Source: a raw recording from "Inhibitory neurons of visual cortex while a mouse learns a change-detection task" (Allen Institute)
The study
Inhibitory neurons of visual cortex are imaged while a mouse learns to detect changes in a visual stimulus. In this training stage static gratings are flashed for 0.25 s, with onsets 0.7506 s apart, and their orientation sometimes changes.

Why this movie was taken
It is one of three randomly drawn windows of the same field and session, not chosen for its content, and may be uneventful. It starts 40.3 min into a 61 min session. Awake, head-fixed female mouse, about 6 months old; two-photon imaging of primary visual cortex (VISp), 169 µm deep. GABAergic neurons (Slc32a1-Cre) express the calcium sensor jGCaMP8s (grey, brighter with activity). Single panel, 0.78 µm per pixel (about 400 µm across), 214 frames, about 0.28 s apart, 0 to 59.71 s. First flash 0.26 s (90°); changes at 13.0 s (180°), 21.3 s (90°), 31.8 s (180°), 41.5 s (90°), 49.1 s (180°) and 56.6 s (90°). Frames are motion- and crosstalk-corrected, averaged in threes and blurred 2 px; with gamma 0.7, brightness is not linear in fluorescence. A frame lasts about as long as a flash, limiting timing. Licks, rewards and running are not included.

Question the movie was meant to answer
Does the activity of these inhibitory neurons vary over the minute, in which cells, and does it bear any relation to the flashes or orientation changes?

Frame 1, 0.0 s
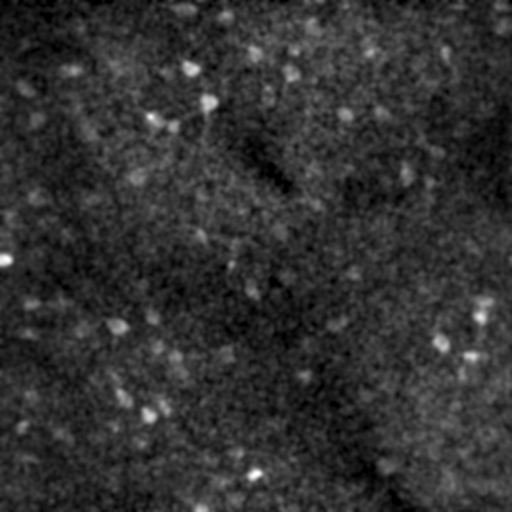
Inhibitory neurons in upper layer 2/3 of visual cortex are restraining and shaping the activity of nearby excitatory cells, which carry no sensor here and stay invisible. The Slc32a1 driver labels all GABAergic classes together. In other work, parvalbumin cells give fast inhibition around the soma, somatostatin cells inhibit dendrites, and VIP cells mostly inhibit other interneurons and often follow arousal or novelty. This movie alone cannot assign a cell to a class. When a labelled neuron spikes, calcium enters through voltage-gated channels, binds jGCaMP8s and brightens the soma, and the signal outlasts the spikes by some hundreds of milliseconds. The test is whether cells follow the repeated flashes, the rarer orientation changes, or the animal's own behavioural state.

At this moment the cortex is in the gap before the next flash. A few dozen scattered somata stand out, with a small minority much brighter, including a loose cluster of four in the close-up. These may be firing, but one frame cannot separate activity from high resting calcium or strong expression. One bright soma sends a thin process, probably a dendrite, into a diffuse haze of labelled neurites and out-of-focus cells. The dark oblique bands are probably blood vessels, which lack sensor or shadow the tissue below.

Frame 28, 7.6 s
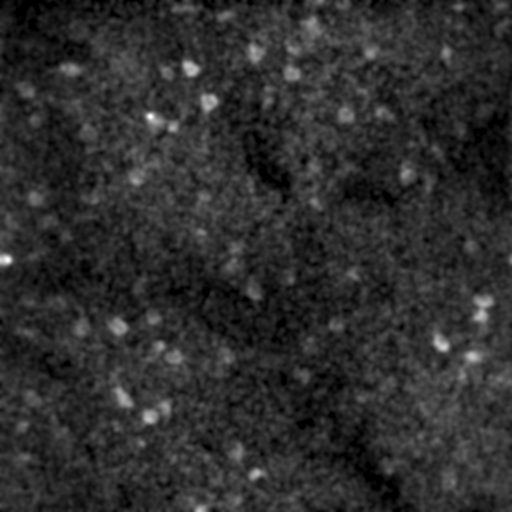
The fine processes of these interneurons probably receive a brief shared drive while the same 90° grating repeats about ten times. Their haze is about 60% brighter at 5.9 s than a moment before, stays raised to 6.4 s, and is back near its earlier level by 7.0 s. No orientation has changed yet, so arousal or network state is the likelier source. Smaller lifts follow nearly every flash, within about 0.4 s of onset, which suggests that the flashes also drive these processes.

Most somata change much less: they rise by about 10% with the haze, and only a quarter rise by more than a fifth. The brightest, including the cluster of four, stay bright throughout, which suits steady firing, high resting calcium or strong expression better than isolated bursts.

One neuron near the lower edge is the clearest exception: it starts bright, declines unevenly over the first six seconds and is dim at 7.6 s. Its firing probably falls, since a drop over seconds outlasts the sensor's own decay; adaptation to the repeated grating or a shift in arousal could explain it. Slight axial brain movement remains an alternative for faint somata, because vessel outlines vary and the thin process seen earlier has faded.

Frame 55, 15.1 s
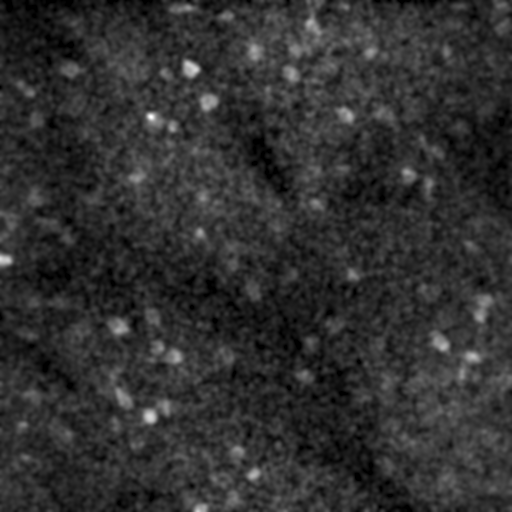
The fine processes of these interneurons probably respond to the flashes themselves. From 7.6 to 15.1 s their haze lifts after each of ten flashes, by about a fifth on average within 0.1 to 0.4 s of onset, and sinks again before the next. Brief input at each flash, with a sensor that largely decays between flashes, would give this rhythm. Stray screen light would peak during the flash, whereas this signal is strongest as the flash ends. At 11.2 and 11.8 s the lifts are slightly larger, perhaps on a small rise in arousal.

The first orientation change, from 90° to 180° at 13.0 s, is followed by a lift no bigger than those after several repeated flashes, so the new orientation adds nothing visible to the shared signal.

Most somata hold their calcium levels across the change, and no group switches on over the next two seconds. The upper cell of the close pair dims just after 7.6 s and fluctuates, then is as bright again at 15.1 s, two seconds after the change; since it did this earlier under one orientation, the change need not be the cause. Slight axial movement shapes some of these differences, because a side vessel sharpens and blurs while nearby faint somata change outline.

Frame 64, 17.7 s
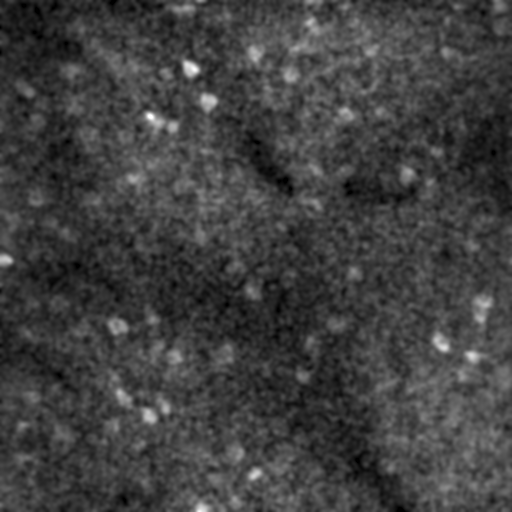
One neuron near the lower edge, probably the one that dimmed earlier, produces a brief calcium rise: it is much brighter at 16.8 s and already down by 17.4 s. A short burst of spikes would fit, since jGCaMP8s can decay that fast. Focus alone explains it less well, because the side vessel is similarly blurred at 15.1 s, when this cell was dimmer. A flash begins at about 16.77 s, but the cell shows no comparable rise at 16.3 s, after the previous flash, so one coincidence does not establish a visual response.

By 17.7 s the neurite haze brightens by about 40% within one frame over much of the upper and lower-right field, while most bright somata change little. The step comes about 0.2 s after a flash begins at 17.5 s, so visual input may help start it, but it is larger than the lifts after the preceding flashes. Shared input or arousal is probably driving many fine processes at once. The side vessel is distinct at both 17.4 and 17.7 s, which makes a focal shift a weaker explanation. The grating has stayed at 180°, so no orientation change triggers either event.

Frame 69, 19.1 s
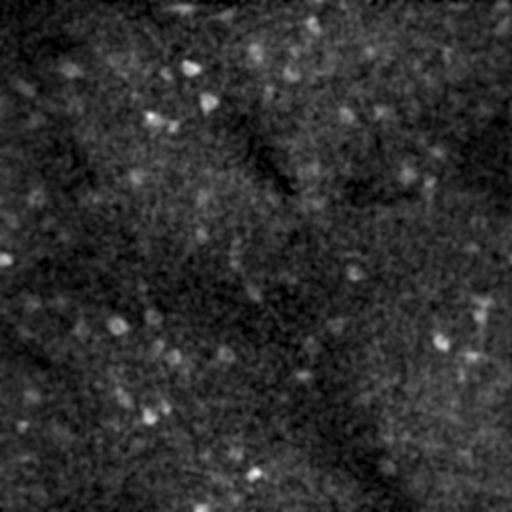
The shared activity in the fine processes of these interneurons is probably subsiding. The haze that lifted by 17.7 s is still high at 17.9 s, then sinks over about a second to its lowest level here at 19.1 s. Flashes begin at about 18.3 and 19.0 s without visibly restoring it, and the grating stays at 180°, so the decline looks more like fading arousal or network drive than a response to each flash. It also outlasts the decay expected of jGCaMP8s after a single burst, so activity probably tapers off rather than stopping at once. Behaviour was not supplied to test this.

The four neurons in the bright cluster hold their calcium levels, so the fall is not a uniform loss of signal. Several faint somata stand out more clearly at 19.1 s, but the lower haze alone could reveal them. The side vessel blurs at 18.2 and 18.5 s and returns at 18.8 s, so focus flickers while the haze keeps falling; axial movement may contribute but does not follow the same course.

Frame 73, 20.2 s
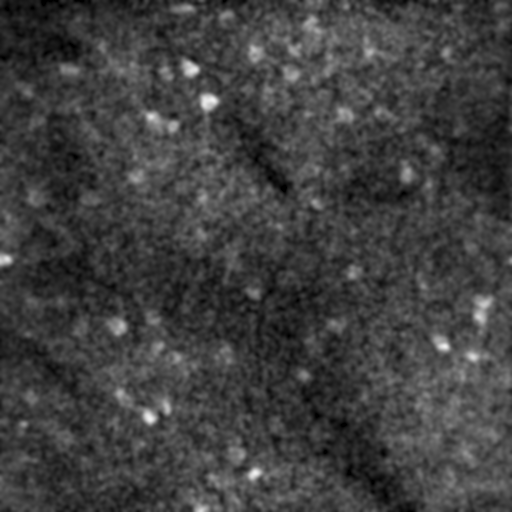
The fine processes of these interneurons probably receive a second wave of shared drive. Their haze stays low from 19.1 to 19.9 s, then brightens by 20.2 s across the upper field, the tissue beside the central vessel and the lower-right area. A jump within about one frame suits many axons and dendrites becoming active together better than one cell firing. The bright somata change much less, although one cell in the cluster brightens slightly and its thin descending process is clearer against the haze.

The preceding flash begins at about 19.78 s, so a visual contribution is possible. However, the flash at about 19.03 s produced no similar lift, and the grating is still at 180°, so arousal or internal network drive remains at least as plausible. Axial movement could also add out-of-focus neurites: the central vessel blurs at 19.6 s and sharpens again by 19.9 s, but the haze rises only afterward, so focus alone does not track it well.

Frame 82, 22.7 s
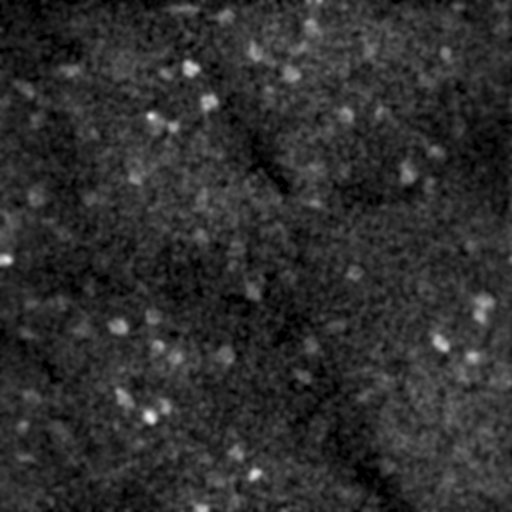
The second wave of shared activity in the fine processes of these interneurons probably tapers off, with one brief renewal. Their haze stays high through 20.7 s and is about a quarter weaker at 21.0 s, before the grating turns to 90° at about 21.3 s, so the change did not end the wave. At 21.6 s, about 0.3 s after the change begins, the haze jumps back almost to the wave's peak for a single frame, then sinks over the next second to its lowest level here at 22.7 s, beside the central vessel and in the lower-right area.

That jump could include a response to the new orientation. However, repeated flashes of an unchanged grating also produce lifts at this delay, some of them larger, so a change-specific part cannot be claimed from it. The slower fall, with flashes continuing, again favours fading arousal or network drive.

Most bright somata hold their calcium levels, and no group clearly switches on after the change. The cluster neuron with the descending process is modestly dimmer than at 20.2 s. Its rim now surrounds a darker centre, probably its nucleus, which usually excludes jGCaMP. Slight axial movement could reveal this ring, so the dimming alone does not establish less spiking.

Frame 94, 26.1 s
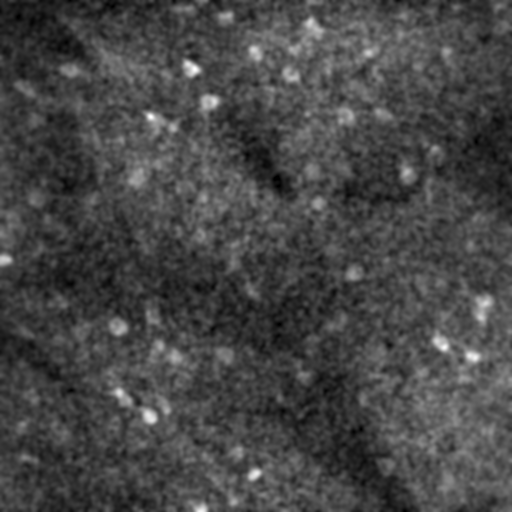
The fine processes of these interneurons probably receive a third wave of shared drive, and this time many cell bodies join it. The haze stays mostly low from 22.7 to 25.5 s, apart from brief lifts at 23.8 and 25.2 s, then brightens by about half in a single frame at 26.1 s, around the central vessel and in the lower-right area. More than half of the bright somata rise by over 15% in that same frame, beyond what the added haze would give, while the others change little. The grating turned to 90° almost five seconds earlier, so the change is not the immediate trigger.

The lifts and the strong rise all come about 0.2 to 0.3 s after a flash onset, which suits visual input to these cells. Their unequal size suggests that arousal or network state sets how large the response is.

A small soma below the central vessel becomes rounder while another fainter one fades, so axial movement probably contributes to single cells. The side vessel is also distinct at 25.5 s, when the haze is still low, so focus alone explains the rise poorly.

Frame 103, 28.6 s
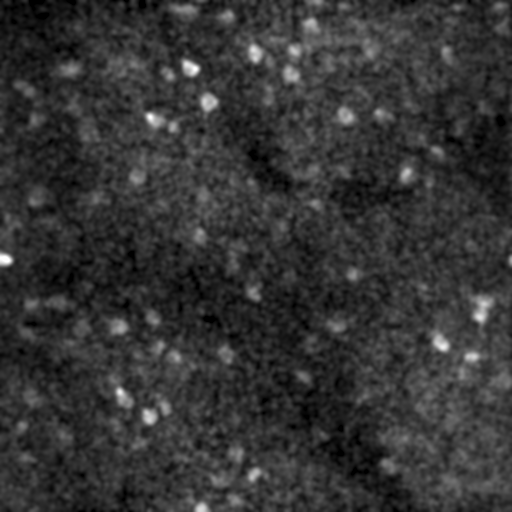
The third wave of shared drive probably recruits most of these interneurons, in their cell bodies as well as their fine processes. The haze stays high from 26.1 to 28.3 s, peaking at 27.5 s, then loses about a third of its brightness by 28.6 s. About two thirds of the bright somata are raised by more than a fifth during it and none clearly falls. One cell of the bright group beside the lower-right haze climbs about a second later than the haze, to more than double its earlier level, and a neuron at the left margin brightens strongly by 28 s.

The wave spans several flashes, and the one at about 28.0 s does not prolong it for long while the grating remains at 90°. Each flash may add a little, yet a slower arousal or network state better explains why the wave starts and stops.

Most somata are still raised at 28.6 s, when the haze has dropped, so calcium or firing in the cell bodies outlasts that in the processes. The bright neuron near the lower edge instead dims through the wave, so the drive is uneven. Focus follows a different course: the small round soma below the central vessel fades between 26.1 and 26.4 s while the haze stays high.

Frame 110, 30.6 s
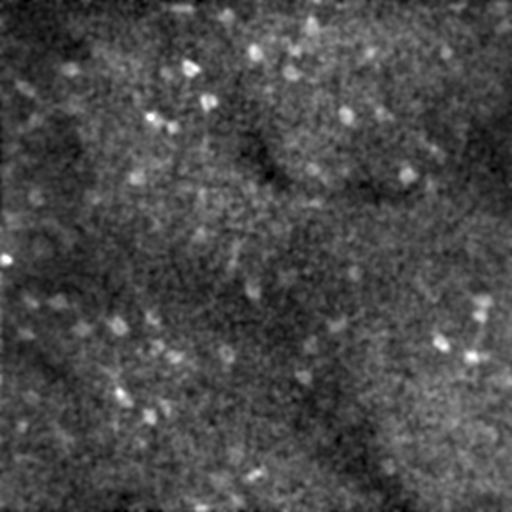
The fine processes of these interneurons and many of their cell bodies probably receive a fourth wave of shared drive. The haze stays low from 28.6 to 30.0 s, lifts slightly at 30.3 s, then brightens strongly by 30.6 s around the central vessel, across the upper field and in the lower-right area. The grating is still 90° and the next change is over a second away, so no orientation change triggers it.

The strong rise comes about 0.3 s after a flash onset, much as the third wave did, yet the flashes at about 28.8 and 29.5 s produced no comparable lift. Visual input arriving in a permissive arousal or network state would fit, but one frame spans too much time to show whether the first lift preceded the flash.

Nearly half of the bright somata rise by more than 15% with the haze at 30.6 s, among them the upper cell of the close pair and the neuron beside the side vessel, while others hold level. The left-margin neuron stays very bright between the waves, so part of the network keeps a raised calcium level when the shared haze is low. Axial movement probably contributes, because the central vessel's outline shrinks and several somata change shape at 30.6 s.

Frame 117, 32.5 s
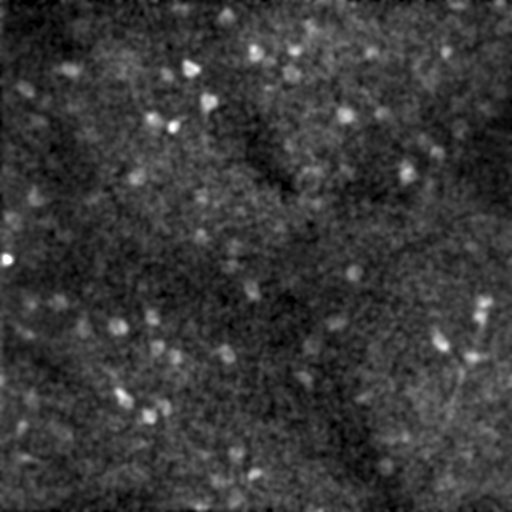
The fourth wave of shared drive peaks in these interneurons while the tissue itself moves. The haze is highest from 30.6 to 31.1 s, and several bright somata reach 1.5 to 2 times their usual level, including the neuron beside the side vessel and the one below the close pair. Over the same second the tissue slips sideways by about 3 µm within the field, probably because the mouse moves. That makes running or another bodily action a plausible source of the drive; in other work, locomotion raises baseline activity in most somatostatin and VIP cells of visual cortex (PMC5946730).

The haze eases by 31.7 s, lifts for one frame at 32.0 s, about 0.2 s after the grating turns to 180° at 31.8 s, then falls from 32.2 to 32.5 s. The lift is modest and resembles those after repeated flashes, so the change at most renews the wave briefly.

The two neurons of the close pair part company. The upper one follows the haze and is dimming by 32.0 s, while its lower neighbour climbs from 31.1 s, before the change, to about twice its usual level at 32.2 to 32.5 s. The lower cell is therefore slower rather than clearly change-driven. Several somata have clearer outlines at 32.5 s, so axial movement may favour one cell over the other.

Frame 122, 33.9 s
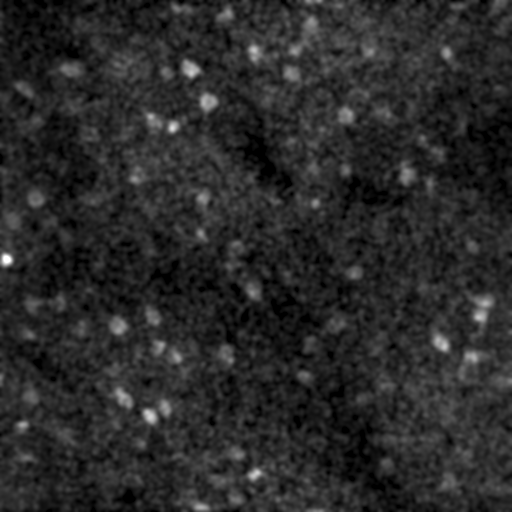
These interneurons lose shared drive in both their fine processes and their cell bodies as the fourth wave finishes. The haze sinks from 32.5 to 33.9 s around the central vessel and in the lower-right area, and most bright somata dim with it, typically by about a quarter. Flashes of the new 180° grating begin at about 32.5 and 33.3 s without visibly restoring either, which again fits a slower arousal or network state limiting how much visual input shows.

The lower cell of the close pair also dims by 33.4 s but stays above its usual level, whereas the upper cell sinks below its own by 33.9 s. The lower cell may be firing less after a slow rise, and its start before the change argues against a simple change response. The left-margin neuron stays very bright, so not every cell follows the fall.

Axial movement probably contributes: the upper cell shrinks to a bright spot beside a fainter body, a small soma near the vessel's end becomes distinct from 33.4 s, and the cluster neuron above the vessel shows its dark nuclear centre from 33.6 s.

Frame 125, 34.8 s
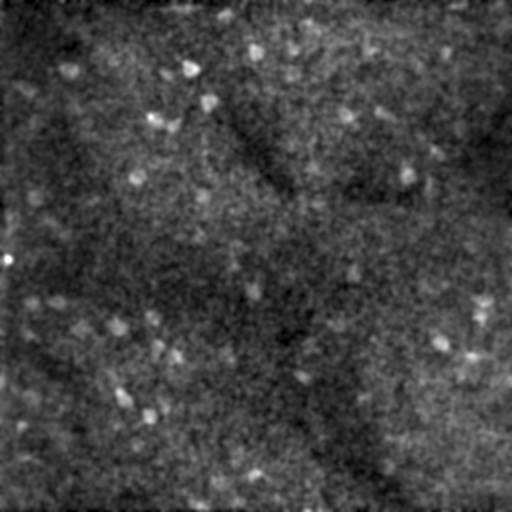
The fine processes of these interneurons and a good part of their cell bodies probably receive a fifth wave of shared drive. The haze is low at 33.9 s, lifts slightly at 34.2 and 34.5 s, then jumps by about half at 34.8 s across the upper field and in the lower-right area. The 180° grating is unchanged, and the last orientation change was three seconds ago. The jump falls in the frame that also contains a flash onset, so visual input may shape it, but the slight rise beforehand suits an arousal or network state building first.

About two fifths of the bright somata brighten with the jump by more than 15%. The upper cell of the close pair already recovers at 34.2 s, while its lower neighbour dims. The tissue again starts to slip sideways at 34.8 s, as it did in the fourth wave, so a movement by the mouse may be linked to the drive.

Focus could contribute, since both cells of the pair change shape. The small soma near the vessel's end fades by 34.2 s, before most of the haze rise, so axial movement alone explains the wave poorly.

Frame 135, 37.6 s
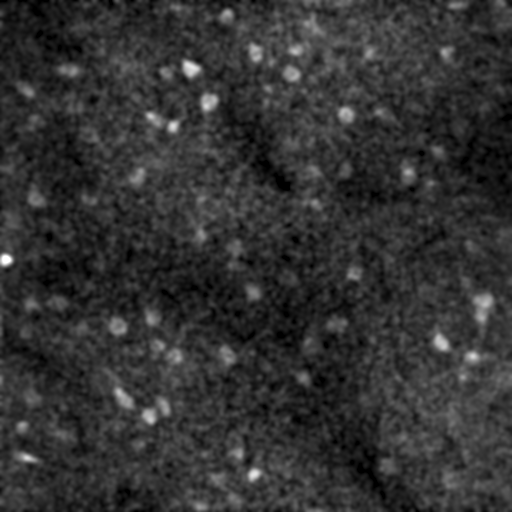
One of these interneurons fires what is probably a strong burst: the thin, tapering cell near the lower left margin brightens more than twofold in one frame at 37.0 s, to over four times its usual level, then fades stepwise through 37.6 s. A sudden rise followed by decay fits calcium entry, and a neighbouring soma keeps its outline and brightness, so focus explains it poorly. The bright neuron near the lower edge also rises at 36.7 to 37.0 s. A flash begins at about 37.04 s, but other flashes bring no such event in the thin cell, and the grating is still 180°.

The fifth wave of shared drive meanwhile ends. The haze stays high through 35.9 s, drops by 36.2 s, lifts weakly around 36.4 to 36.7 s and is lowest at 37.6 s. The tissue slips furthest, about 5 µm, at 35.0 to 35.3 s and is back by 35.9 s, so the wave's early part probably accompanies a movement by the mouse.

The upper cell of the close pair dims as the wave ends, while the lower one is raised from 35.9 s with no orientation change, which makes its similar rise at 32.5 s look less like a change response. Nuclear rings appear as the haze falls, so focus may still affect this pair.

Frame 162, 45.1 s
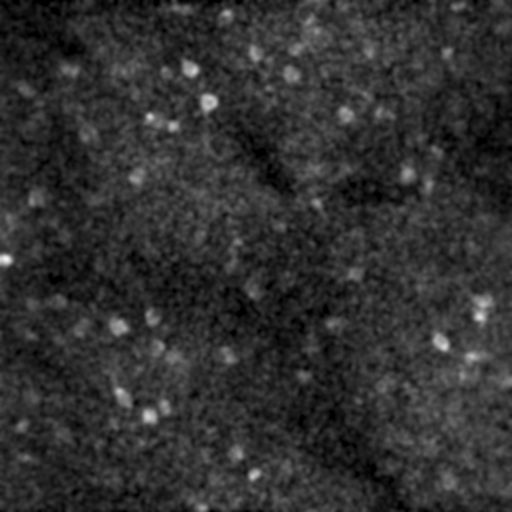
Most of these interneurons hold their calcium levels through the change to 90° at 41.5 s. The haze of their processes lifts for a single frame at 41.8 s, about 0.3 s after the change begins, by some 40%, and is back down by 42.3 s. This is among the larger lifts after a flash outside the waves, so it may include a change response, but some repeated flashes gave as much and earlier changes gave less. No group of somata switches on in the next second or by 45.1 s, which argues against a sustained population response. No strong wave occurs here.

The thin cell near the lower left margin keeps fading for about two seconds, to near its usual level by about 40 s. That outlasts the sensor's decay after a single burst, so its firing probably tapers off. The left-margin neuron, very bright until about 39 s, also starts a slow decline, as if a sustained state were ending.

The bright neuron near the lower edge is dim around 40.1 s and recovers from 41.5 to 42.6 s. It fluctuated before without a change, so a link to the grating is weak. Axial movement probably shapes later differences: several round somata soften, while an elongated one emerges beside the side vessel by 43.7 s.

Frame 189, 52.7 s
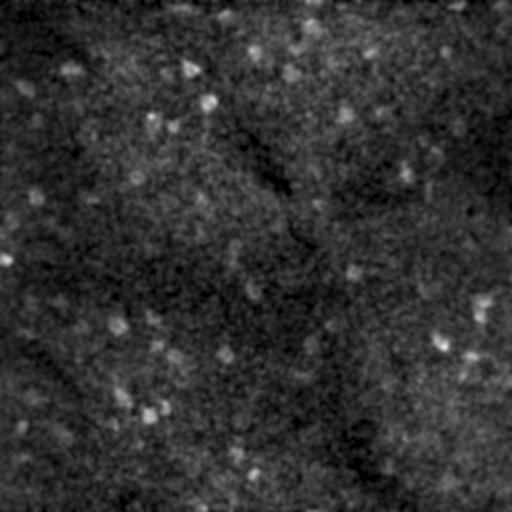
The fine processes of these interneurons probably receive another, weaker wave of shared drive, before the orientation change. Their haze is raised from 45.7 to 47.9 s, unevenly and most clearly in the lower-right area, then is lower by 48.8 s, just before the grating turns to 180° at 49.1 s. It stays low at 50.2 s, about 1 s after the change, and recovers only modestly later. This change brings no lift beyond those after repeated flashes, and no group of somata switches on.

Most somata hardly follow this wave, unlike strongly shared drive. The bright neuron near the lower edge is an exception: it is brightest at about 47.1 to 47.4 s and dimmer by 48.8 s, so it may share the wave.

In the close pair, the upper cell outshines its neighbour at 48.8 s, when the haze is low, so their ranking does not simply follow the shared state. Axial movement contributes by 52.7 s: the upper cell again becomes a spot on a fainter body, and a thin dark branch, probably a vessel, appears beyond the central one.

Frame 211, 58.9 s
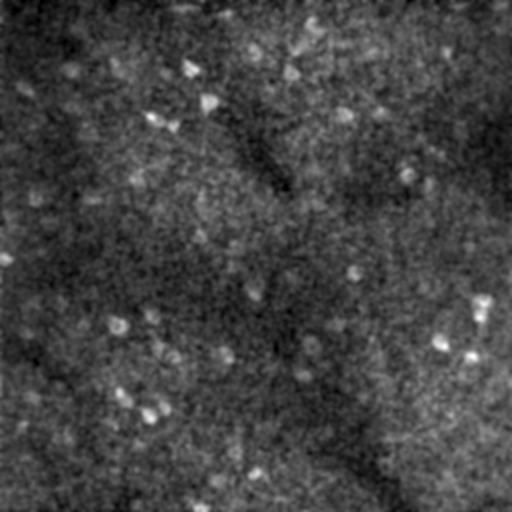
The fine processes of these interneurons probably receive a further wave of shared drive as the minute ends. Their haze flickers modestly from 52.7 to 55.8 s and lifts at 56.1 s, before the change. It lifts again for one frame at 56.9 s, about 0.3 s after the change to 90°, and eases by 57.5 s. It is then moderately raised from 57.7 to 58.6 s and strongest by 58.9 s in the upper field and lower-right area. The lift after the change could include a change response, but it is no larger than lifts seen without one, and no group of somata switches on with it. The strongest level comes more than two seconds after the change, so arousal or network state remains likelier as the main drive.

The bright group beside the lower-right haze brightens by 58.9 s, one of its cells from about 57.7 s, as does the upper cell of the close pair, so these are probably firing more. Added neurite light and axial movement could contribute, since nuclear rings appear in several faint cells.

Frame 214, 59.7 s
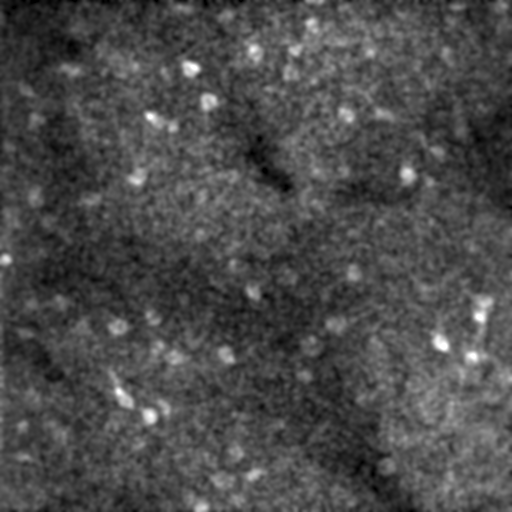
The last wave of shared drive probably still reaches the fine processes and many cell bodies of these interneurons as the movie ends. The haze stays high from 58.9 to 59.7 s in the upper field, beside the central vessel and in the lower-right area. It persists through the grey gap between flashes at about 58.8 and 59.6 s, which suits a sustained arousal or network state better than a brief response to each flash. The grating is unchanged, and the wave's full length cannot be judged.

About half of the bright somata are raised by more than 15% over their level just before the wave. Two of them, one below the close pair and one near the side vessel, brighten clearly from 59.1 s and stay brighter. The uppermost cell of the bright group beside the lower-right haze dims instead, so the drive again reaches cell bodies unevenly. At 59.1 s the tissue slips sideways by about 2 µm, as in the fourth and fifth waves, so the mouse probably moves again.

Axial movement remains a rival for some soma changes: a neuron in the lower-left group shows a tapering process at 59.1 s, loses it at 59.4 s and shows it again at 59.7 s, too quickly for growth.

